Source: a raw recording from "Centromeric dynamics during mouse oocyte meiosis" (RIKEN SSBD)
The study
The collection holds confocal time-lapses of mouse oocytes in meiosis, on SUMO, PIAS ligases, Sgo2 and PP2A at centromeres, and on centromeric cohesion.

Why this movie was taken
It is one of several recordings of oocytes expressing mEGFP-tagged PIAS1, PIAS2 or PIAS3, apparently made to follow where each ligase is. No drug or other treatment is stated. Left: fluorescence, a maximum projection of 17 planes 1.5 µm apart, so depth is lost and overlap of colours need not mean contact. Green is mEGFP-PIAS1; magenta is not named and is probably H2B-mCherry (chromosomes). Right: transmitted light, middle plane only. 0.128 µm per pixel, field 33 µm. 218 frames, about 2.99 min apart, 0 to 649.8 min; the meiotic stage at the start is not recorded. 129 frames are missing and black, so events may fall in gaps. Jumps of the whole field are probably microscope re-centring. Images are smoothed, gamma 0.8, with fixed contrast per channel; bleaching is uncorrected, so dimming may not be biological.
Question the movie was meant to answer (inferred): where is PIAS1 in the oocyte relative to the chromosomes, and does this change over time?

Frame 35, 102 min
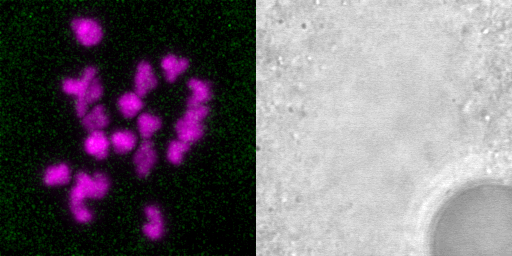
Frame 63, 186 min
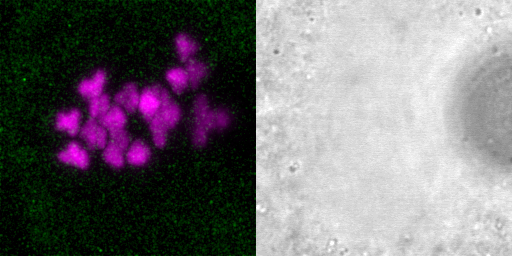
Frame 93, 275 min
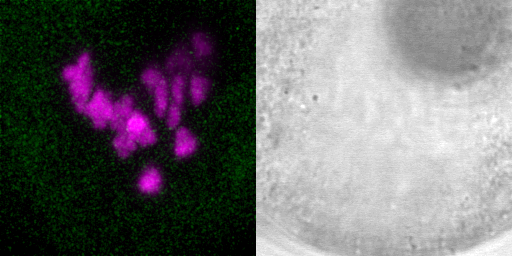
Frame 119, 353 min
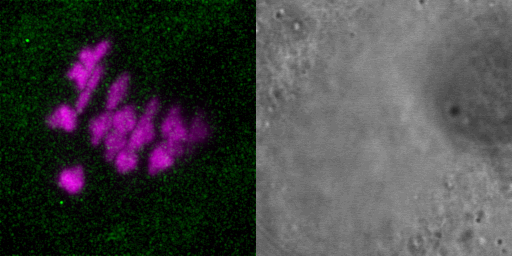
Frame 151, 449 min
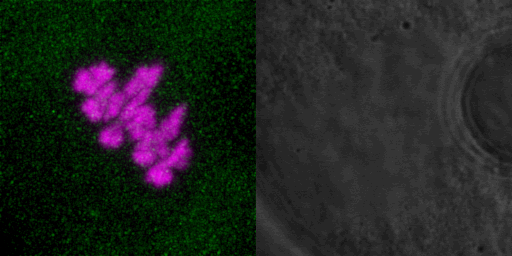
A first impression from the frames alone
PIAS1 is undetectable on prometaphase I bivalents but heavily loaded on prometaphase II chromosomes. Seen: from about 102 to 449 min bivalents show no mEGFP-PIAS1 above the surrounding cytoplasm, whereas at 581-650 min most rods carry bright patches or streaks. Diffuse signal rises only modestly, so the change looks like gained affinity more than gained protein. Established: Cdk1 is normally high in both prometaphases, so Cdk1 level alone does not separate them. Inference: an irreversible change around anaphase I may create or expose binding sites, such as arm cohesin cleavage, loss of homolog pairing, a SUMO-modified scaffold or a phosphatase-driven change. Slow accumulation of expressed protein is the main competing explanation.

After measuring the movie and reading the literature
PIAS1 joins egg chromosomes around first separation
In all four mouse eggs examined, a tagged SUMO-attaching enzyme, PIAS1, was absent or very faint on chromosomes for most of the first division and became visible on them around the first separation, but it stayed strong into the second division in only two of them by the end of the recordings.

The tests that would settle the cause (holding oocytes in metaphase I, blocking separase, staining endogenous PIAS1, matching expression) cannot be done with these movies. What follows is localization of a tagged protein in four oocytes.

The reader saw that mEGFP-PIAS1 is missing from chromosomes in prometaphase I and abundant in prometaphase II. In this movie that is right. From 102 to 449 min chromosomes are no brighter than cytoplasm (ratio 1.05 +/- 0.07, 48 frames); late, the ratio is 3.3 and 43% of chromosome pixels stand out. The measure detects the germinal vesicle (5.7). H2B falls while green rises, so bleed-through does not explain it.

The contrast before and after anaphase I appears in 4 of 4 PIAS1 oocytes, with a weak early signal in L10. Heavy loading kept to the end of the movie appears in only 2 of 4 (main, L2); it fades in L10 and L13. One PIAS2 oocyte shows no foci and a weak diffuse excess; PIAS3 is uninformative.

Timing differs from the reader's account. Signal is visible at anaphase and telophase I in all four. In L2 foci grow on bivalents from about 437 min, and sets visibly part at 541 min. Main has a weak version at 460-475 min. L10 and L13 show no foci before separation, so early onset is a 1-of-4 finding with weak support from a second.

Amount of protein is not the whole story: ratio doubles in main over a 1.4x cytoplasmic rise and triples in L2 over a 1.3x rise, and later falls in two oocytes at steady cytoplasm. But cytoplasm rises about 4x over the whole main movie, so "only modestly" is true only of the late part, and threshold assembly is open. An irreversible event at anaphase I is not needed to start loading in L2, yet remains possible in L10 and L13. Any cytoplasmic trigger is inference.

Could the data format produce this? Projection and compaction inflate telophase values, but integrated excess stays high after chromosomes spread. Clipping at black could hide weak early binding, making "undetectable" a limit, not zero. Missing frames hide anaphase onset in main. L2's plate is seen largely face-on, so early separation along the optical axis could be partly hidden; bivalent outlines persist to frame 178, which makes 100 min of hidden separation unlikely but not excluded.

Ding et al. 2018 is almost certainly the source; I could not read it. The nearest paper opened, PMC12436617, says PIAS is needed for cohesin maintenance after anaphase I. With a file named Fig1B, the main contrast is very probably published. Early onset and later fading may be left, on one or two oocytes each.

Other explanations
1. Slow accumulation of expressed protein, alone or with a binding threshold. For: cytoplasm rises about 4x in main and about 5x in L2; loading in L2 is gradual. Against: ratio changes greatly over a 1.3-1.5x rise; bound signal falls at steady cytoplasm in 2 of 4; L13, with the brightest displayed cytoplasm, loads weakest (contrast is per movie, so this is weak evidence). About 20%.
2. Irreversible anaphase I event (arm cohesin cleavage, loss of pairing). For: L10 and L13 show foci only after separation; main's onset falls largely in a gap. Against: L2 foci on bivalents about 100 min before visible separation; later fall in 2 of 4. As sole trigger about 25%; as a booster, open.
3. Aggregation of overexpressed fusion on chromosomes. For: late bright lumps and streaks in main and L2; no endogenous stain. Against: spots lie on chromosomes, at most one outside. About 15% for the late extra load.
4. Projection, compaction or focus. Compaction in telophase does raise a maximum projection, but integrated excess also rises, 2 to 389 (frames 151, 205), after chromosomes have spread again. Under 5% for the main contrast.
5. Oocyte health or imaging stress as the reason for variable meiosis II load: not testable.

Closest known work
Nearest opened paper: PMC12436617 (passages). Same: mouse oocytes, PIAS/SUMO acting after anaphase I, citing Ding 2018. Differs: no PIAS imaging in the passages read. Left beyond it: the time course of PIAS1 on chromosomes, which Ding 2018 probably shows.
- Ding et al. 2018 (no PMC id, NOT opened): very probably these same movies.
- PMC9194678 (passages): endogenous PML with SUMO2/3 around chromosomes in MI and MII mouse oocytes; no PIAS1 passage found.
- PMC11496499 (passages): Aurora B and SUMO-2/3 in mouse oocytes; no PIAS1 localization found.
- PMC6679583 (passages): C. elegans oocytes, SUMO conjugation peaks in metaphase to early anaphase I, on the mid-bivalent ring; different organism and site.
- PMC1762334 (passages): human PIAS-gamma in mitotic sister separation; different ligase and division.
- PMC5222697 (abstract only): GEI-17/PIAS needed for the C. elegans ring complex.
- PMC8629431 (opened) and PMC7617652 (opened): no SUMO or PIAS content found.

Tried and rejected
Rejected: H2B bleed-through as the cause in main (red falls 123 to 55 while green rises); bleaching and saturation (would reduce the rise).

Measurements against my reading:
- L10 meiosis I ratio 1.17-1.26, fraction >4 SD 0.009-0.011 against 0.0013-0.0017 in ring: weak early signal or bleed-through.
- L10 just before anaphase (frames 131-140): ratio 1.04, no foci. L13 before anaphase (154-176): ratio 1.15 but fraction 0.001, same as ring.
- PIAS2 L1: ratio touches about 1.5 after anaphase, mean 1.16, fraction 0.000.
- PIAS3 L5: ratio 2.1-3.1 on bivalents throughout meiosis I, possibly bleed-through.
- Spots in L2 are not nearer the chromosome edge than average, and 32-36 is below the 40 expected, so "centromeric" is not shown. Late signal in main forms patches and streaks along rods.
- Polar body: L2 clearly loses signal (integral 87-104 per set at anaphase; ratio 1.4 at frame 220). In L10 the outer set was already weaker at anaphase (3 vs 13, frame 142) and polar-body cytoplasm is poor in PIAS1. L13 has the opposite, a bright set at the image edge (ratio 2.30, frame 216). So I dropped my general polar-body-loss claim.
- Some polar-body integrals are negative because the local ring includes oocyte cytoplasm.
- Absolute levels cannot be compared between movies.

